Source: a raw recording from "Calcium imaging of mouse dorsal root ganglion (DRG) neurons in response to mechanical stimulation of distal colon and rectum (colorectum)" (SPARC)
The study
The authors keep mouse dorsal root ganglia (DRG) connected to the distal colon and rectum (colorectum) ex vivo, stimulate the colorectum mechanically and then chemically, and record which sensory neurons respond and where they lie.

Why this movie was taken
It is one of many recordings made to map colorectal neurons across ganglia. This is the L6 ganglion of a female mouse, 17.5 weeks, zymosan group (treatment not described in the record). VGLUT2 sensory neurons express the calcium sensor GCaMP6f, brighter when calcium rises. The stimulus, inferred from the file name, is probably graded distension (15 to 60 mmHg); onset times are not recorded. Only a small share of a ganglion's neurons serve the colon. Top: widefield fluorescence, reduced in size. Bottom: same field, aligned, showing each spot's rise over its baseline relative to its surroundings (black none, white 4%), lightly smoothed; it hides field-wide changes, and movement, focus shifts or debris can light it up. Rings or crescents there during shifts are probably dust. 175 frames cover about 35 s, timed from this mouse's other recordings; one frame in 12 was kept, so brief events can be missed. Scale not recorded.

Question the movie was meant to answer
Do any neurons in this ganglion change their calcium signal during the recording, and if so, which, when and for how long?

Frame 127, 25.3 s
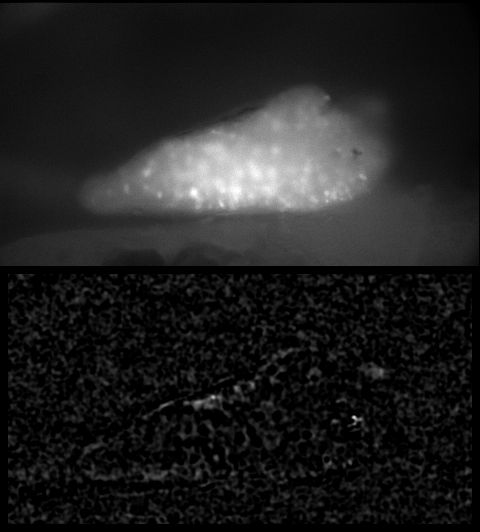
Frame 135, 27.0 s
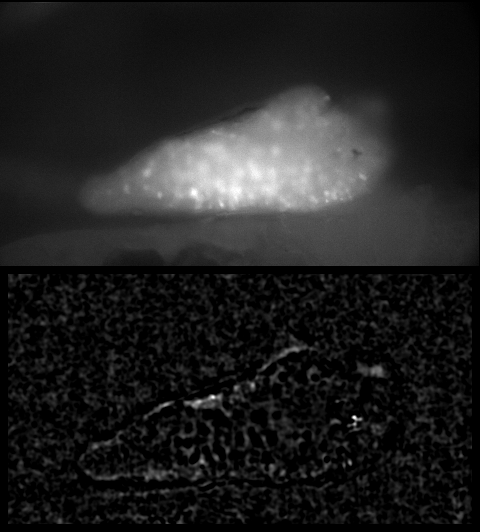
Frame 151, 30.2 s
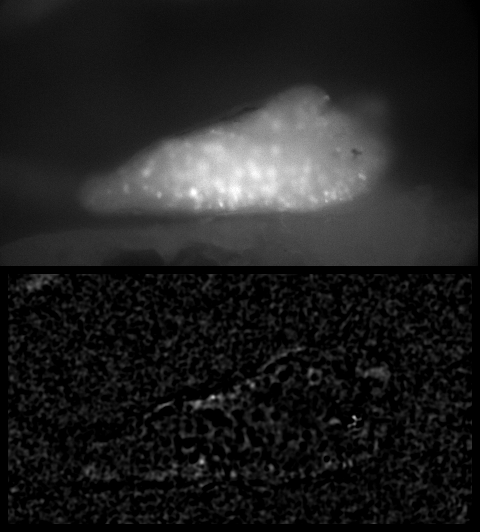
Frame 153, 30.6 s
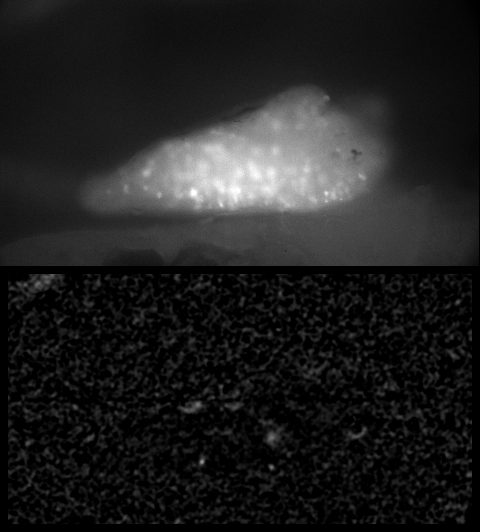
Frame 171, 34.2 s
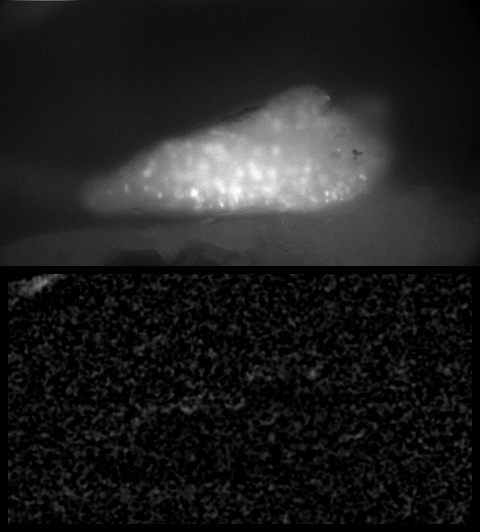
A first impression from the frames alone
Late, abrupt calcium rise in one small soma during the fourth hold, outlasting the release. Seen: nothing at this soma until about 26.8 s, then a jump to about 2.5% by 27.2 s, roughly 1.6 s after the ganglion shifted. The soma is still raised at 30.6 and 31.0 s, when rims, margin and specks have gone dark, and fades by about 33 to 34 s. Known: voltage-gated calcium entry gives a fast GCaMP6f rise and a slower fall. Inference: this is the best candidate for a high-threshold colorectal afferent. The notes also report a rise of about 5% in this cell during mucosal flow in another recording, so it may combine late recruitment by strong stretch with sensitivity to flow. Unexplained: why it starts well into a steady hold instead of at its onset. Slow stretch of the gut wall, a secondary contraction or a delayed spike burst are possible. Caveat: crescents elsewhere also fade slowly after release, so slow settling of the tissue could contribute to the decay.

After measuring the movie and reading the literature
Gut-sensing neuron lights up late during stretch
In one recording, one small sensory neuron stayed dark through three weaker gut stretches and then brightened about 1.7 seconds into the strongest one; whether that delay repeats, and what causes it, could not be tested.

Not tested, and needed: a repeat at this focal plane, full-rate frames, gut pressure and a contraction block. The account below is one cell with one late rise in the one distension recording that can show it.

Seen. Most of what lights up in the fourth hold is movement, but one small cell near the long margin is not. In raw, unaligned frames it stays near baseline for about 1.6 s after the ganglion shifts at 25.1 s, then rises 3-5% within about three kept frames, at 26.6-27.1 s. The same comparison at 107 other soma-like points has SD 0.39% and maximum 1.25%, against 3.6% here. The ganglion flips between two sub-pixel positions, and the cell rises in each. After release it is still 2.3% up, and has faded by about 33-34 s. Alignment and smoothing did not create the jump; keeping one frame in 12 limits its timing to about 0.2 s.

The same spot, within a pixel, rises 5.9% in the flow recording at the same plane. There the tissue first moves at about 6 s and the cell rises at about 11.5 s.

Against. From the pre-hold frames the late rise is only 2.2%. Motion shifts the trace by 1-2% elsewhere and shapes the plateau, and a similar 2% appears in the last second during another shift. Neither of two repeat distension recordings shows the cell. They are at other planes where it is not detected under flow either, so they are uninformative rather than negative.

Inferred. The best reading is a colorectal afferent recruited late. "High-threshold" rests on silence in three lower holds of one trial, in a soma hidden in haze. The slow fall fits overlapping transients of about 1.3 s each.

The delay's cause is open. Ganglion displacement mostly jumps at once but creeps on through the hold, so late-rising wall stress is plausible. A contraction is possible: the paper's bath list lacks nifedipine, which the 2019 list includes. In flow a second movement follows the cell's rise closely, but their order is insecure, and in distension no movement marks the jump. A few late spikes, or coincidence, remain possible.

The nearest paper opened, PMC6513768, reports high-threshold and shear-sensitive afferents in the same kind of preparation; cells answering both respond at all four pressures. What is left as new is a late onset, and perhaps an unclassified profile, in one cell: a lead, not a result.

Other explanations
1. Motion or focus artefact: about 5%. Against: displacement starts 8-9 frames earlier; T rises in both displacement states; 107 points stay within 1.25%. For: motion moves T's trace by 1-2% elsewhere and shapes its plateau.

2. Late gut contraction: about 20%. For: in flow, T rises at f58-59 (about 11.5 s), some 5.5 s after tissue first moved at f30-32, and a second movement is clear from f60. The paper's bath list has no nifedipine, the 2019 list has it. Against: no event at f133-135 in distension. T seems to lead the second flow movement by 1-2 frames, but slight drift from f56 (1.05-1.09 of noise) makes the order insecure.

3. Slow filling or tissue creep: about 30%; no pressure trace.

4. Few or irregular spikes near threshold, late by chance: about 25%. The 2019 paper says colorectal afferents at threshold fire only a few spikes in seconds.

5. Spontaneous activity: about 15-20%. One event per movie in two movies cannot exclude coincidence.

6. Slow settling explains all persistence: unlikely; T +2.3% against at most 0.85% elsewhere. A part cannot be excluded.

Rivals 2 and 3 make up the 50% above; the rest is for other causes.

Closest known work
Nearest opened: PMC6513768 (selected passages). Same kind of preparation, indicator and stimuli, 791 afferents, including high-threshold distension and shear responders in L6. Differs: cells answering both stimuli are classed as muscular-mucosal, responding at all four pressures; no onset latency in the passages read. Left as new: a late onset within a hold, and possibly a highest-pressure-plus-flow profile, each in 1 cell.

PMC7991386 (opened): same scheme; source group's methods paper.

PMC3791392 (opened by keyword): maintained stretch gives maintained calcium firing in mouse colon afferent endings with nifedipine present, so contraction is not required. Endings, not somata; no delayed recruitment in the passages read.

PMC7954293 (abstract only): infusion into mouse colon evokes periodic contractions; no afferents recorded.

PMC5106201 (abstract only): in vivo GCaMP of somatosensory neurons; background.

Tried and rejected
Lyr1 and Lyr3 searched for T by local registration and, in Lyr1 only, with apertures up to 8 px: no response found; treated as uninformative, not as a negative.

A post-release spot in Lyr3_2d at (254,195) looked like a repeat, but lies about 11 px from T's mapped site and climbs from hold 3; not counted as T.

Ganglion-wide shifts flip between sub-pixel values, perhaps fixed dust competing with tissue; replaced by template projection and within-state comparison.

Processing check: the onset was re-measured on unaligned, unsmoothed top-panel frames, so the alignment, baseline and smoothing of the lower panel did not create it. Keeping 1 frame in 12 limits timing to about 0.2 s and could hide brief spikes; size reduction and 8-bit depth dilute small signals.

Searches on delayed responses found no match; not exhaustive.

